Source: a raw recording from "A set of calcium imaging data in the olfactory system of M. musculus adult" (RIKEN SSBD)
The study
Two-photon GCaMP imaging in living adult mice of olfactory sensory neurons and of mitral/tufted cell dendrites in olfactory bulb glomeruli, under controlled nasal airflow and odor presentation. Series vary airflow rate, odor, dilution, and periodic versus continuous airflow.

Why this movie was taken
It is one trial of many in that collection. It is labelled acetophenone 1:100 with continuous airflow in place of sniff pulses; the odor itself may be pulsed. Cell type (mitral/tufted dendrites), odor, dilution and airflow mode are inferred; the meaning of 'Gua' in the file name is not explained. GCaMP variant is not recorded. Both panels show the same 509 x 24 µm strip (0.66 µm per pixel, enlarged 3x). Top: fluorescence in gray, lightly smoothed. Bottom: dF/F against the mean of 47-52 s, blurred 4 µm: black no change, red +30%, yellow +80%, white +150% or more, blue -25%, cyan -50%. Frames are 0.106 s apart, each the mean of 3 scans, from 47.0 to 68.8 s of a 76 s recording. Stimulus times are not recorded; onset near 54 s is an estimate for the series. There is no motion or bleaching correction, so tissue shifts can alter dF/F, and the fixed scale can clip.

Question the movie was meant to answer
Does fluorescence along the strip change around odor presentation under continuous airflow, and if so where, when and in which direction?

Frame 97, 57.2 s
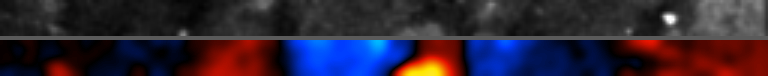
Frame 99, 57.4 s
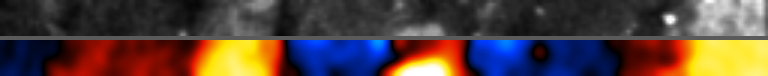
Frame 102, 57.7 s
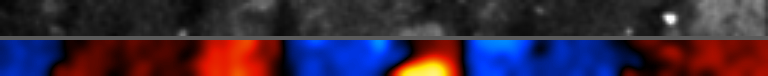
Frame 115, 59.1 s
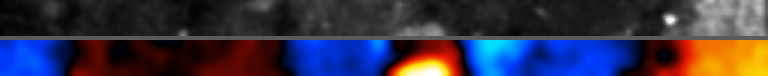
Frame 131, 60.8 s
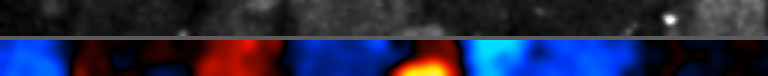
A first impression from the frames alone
Three strongly excited glomerular areas pass into suppression that deepens after the last volley and lasts to the end. Frames: all three areas rise strongly at 54.7-54.8 s, fade by about 56.5-57 s while other glomeruli keep pulsing, and then fall below baseline. They stay at about -25 to -50% through 68.8 s, about 8 s after the last volley. The smaller tuft deepens from about -37% at 58-59 s to -40 to -50% after the rhythm stops, and its pre-odor bursts do not clearly return. Established: sensory-neuron adaptation and GABA-B presynaptic inhibition can outlast a stimulus, while fast GABA-A inhibition normally does not. Inference: tonic drive to these dendrites, or their intrinsic spiking, is switched off in a glomerulus-specific way. Deepening after likely odor offset is hard to explain as inhibition that follows current odor input.

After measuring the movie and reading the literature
Three odor-excited glomeruli go dark afterward
In one trial, three of eight patches measured in a mouse's smell center responded strongly to an odor, lost that signal within about two and a half seconds, fell well below their resting level and stayed there to the end of the clip, eight seconds after the odor rhythm stopped, while the other five returned to or near their resting level.

The experiments that would settle the cause were not possible here: no sensory-axon imaging, no nerve stimulation, no drug and no second trial. What follows is one trial with eight areas chosen after viewing.

Mitral and tufted cell dendrites usually follow odor input and return to rest. In 3 of 8 areas they did not. These three rose strongly at 54.7 s and stayed high at the first gap between volleys. They decayed while neighbors still followed the rhythm, and crossed baseline at about 57 s. At 62-66 s they lay at -26 to -42% in the dF/F panel and -54 to -72% in the gray panel. Every pixel in them was down, and every frame from 62 s on lay below the lowest pre-odor frame. Their end brightness is near that of dark gaps. The other five areas averaged between -2 and +14%. The smaller tuft's fluctuations shrank fivefold.

Processing is an unlikely cause. The gray panel shows the same fall without the baseline division. The bead's position, and the texture of three areas that did not go dark, are stable, and no lateral shift explains the loss. Still, the smaller tuft's own texture changes (correlation 0.51), so a local axial change there is not excluded.

Two parts of the first reading weaken. Deepening after the last volley exists, but dark gaps step down equally, so it is no evidence for a post-odor process. Exponential fits leave up to 0.05 unexplained. Nor are the three simply the strongest: a nearby spot peaks higher than two of them and does not go dark. Slow recovery begins in two of the three.

Persistence between volleys goes better with later darkness than peak size (Spearman -0.95 against -0.83, 8 areas). That suggests saturated receptor neurons that then lose drive. Against it, the far-left area still followed volleys 2 and 3, and in the gray panel the spot persists as much as the smaller tuft. Published work supports the parts: suppression mirrors lower glutamate input, habituation is largely peripheral, and resting activity depends on sensory firing. Mitral refractoriness, lateral inhibition and presynaptic inhibition remain open. I put lost sensory drive at about one half.

The nearest paper opened is PMC8059884, which already shows adapting and biphasic glomeruli. What may be new is duration and depth after strong excitation. The likely source paper and Lecoq 2009 could not be read. The volleys also sit oddly with the inferred 'continuous airflow' label.

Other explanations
1. Postsynaptic change in mitral/tufted cells (afterhyperpolarization, down-state, burst termination), ~16%. For: mitral bursts end in an extended refractory period (PMC4254087); the smaller tuft loses its fluctuations. Against: mitral bursts are asynchronous among neighbors, yet 100% of pixels in each area fall.
2. Lateral or intraglomerular inhibition, ~14%. For: more excitation goes with more suppression, and decreasing or non-monotonic output is tied to high-affinity input (PMC11908152); the central glomerulus is suppressed during odor. Against: the central glomerulus recovers by 62-63 s while these three do not.
3. Presynaptic GABA-B/D2 inhibition of terminals, ~12%. For: glomerulus-specific and slow. Against: >8 s is long (established knowledge), and nothing here separates it from peripheral loss.
4. Focus shift, drift or bleaching, ~5%. Against: bead position shifts <=0.35 displayed px; texture of the right tuft, central and x200-275 areas correlates 0.96-0.99 before and after; best lateral shift is <=2 px everywhere; three other areas end brighter. For: smaller-tuft texture correlation is only 0.51 and no shift restores it; the bead peak is saturated. A local axial change in that one tuft is not excluded.
5. Baseline raised by an earlier stimulus before 47 s, ~3%. Against: pre-odor slopes are flat in all three. Stimulus history is unknown.

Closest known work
Nearest paper opened: PMC8059884, glutamate and calcium imaging of mitral/tufted glomeruli. Same: adapting, suppressive and biphasic responses (3.5% of pairs), adaptation more common and stronger at higher concentration, suppression mirrored in input. What is left as new: suppression lasting >8 s after the last volley in strongly excited glomeruli, near local background, in 3 of 8 areas of one trial.

Others opened:
- PMC8474650: output adapts more than input; rare polarity changes (18/500), but after slow rises.
- PMC7198493: repeated odor or airflow silences receptor neurons below basal firing, for ~4.7 s after a puff; only in OMP-knockout neurons, controls kept firing.
- PMC4585128: glomerular habituation for minutes, peripheral; sub-baseline signal not described in the passages read.
- PMC5719977: stronger initial mitral responses adapt more.
- PMC4219419: tufted cells adapt fast; no off responses detected.
- PMC11908152: non-monotonic output, stated not to be rapid adaptation.
- PMC13116878: basal activity map.
- PMC4254087: mitral burst refractoriness.
- PMC6597857: detecting suppression depends on baseline activity.
- PMC7335155 and PMC6175855: read for suppression; nothing matching in the passages returned.

Not opened: Lecoq 2009 (PMC6666444), probably closer, not in the open collection; known only by title and citation.

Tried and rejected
- Could processing create it? The strip excerpt, 3-scan mean, 4 um blur and lack of offset subtraction cannot make a loss in 3 areas with gain in others. Not subtracting the offset makes the fall look smaller (-42% against -72% in the smaller tuft). The gray panel, made without the baseline division, shows the same. Choosing 47-52 s as baseline matters only if activity was unusual then; pre-odor slopes are flat. The excerpt ends at 68.8 s of 76 s, so full recovery is unseen.
- Clipping: at most 4.6% of smaller-tuft values at the -50% floor late; onset clips in 30% of far-left and 26% of spot values, which limits ranking by peak.
- Duplicate frames: none.
- Lateral shift: no shift explains it.
- Deepening as a separate post-odor event: not supported, because dark gaps step equally, though exponential fits leave up to 0.05 unexplained.
- 'Strongest response predicts darkness': rejected by the x405-440 spot.
- Earlier statement that the three hardly follow volleys: narrowed, since the far-left area follows volleys 2 and 3.
- Scripts in checks stopped on errors; only lines printed before the error are used from a check.

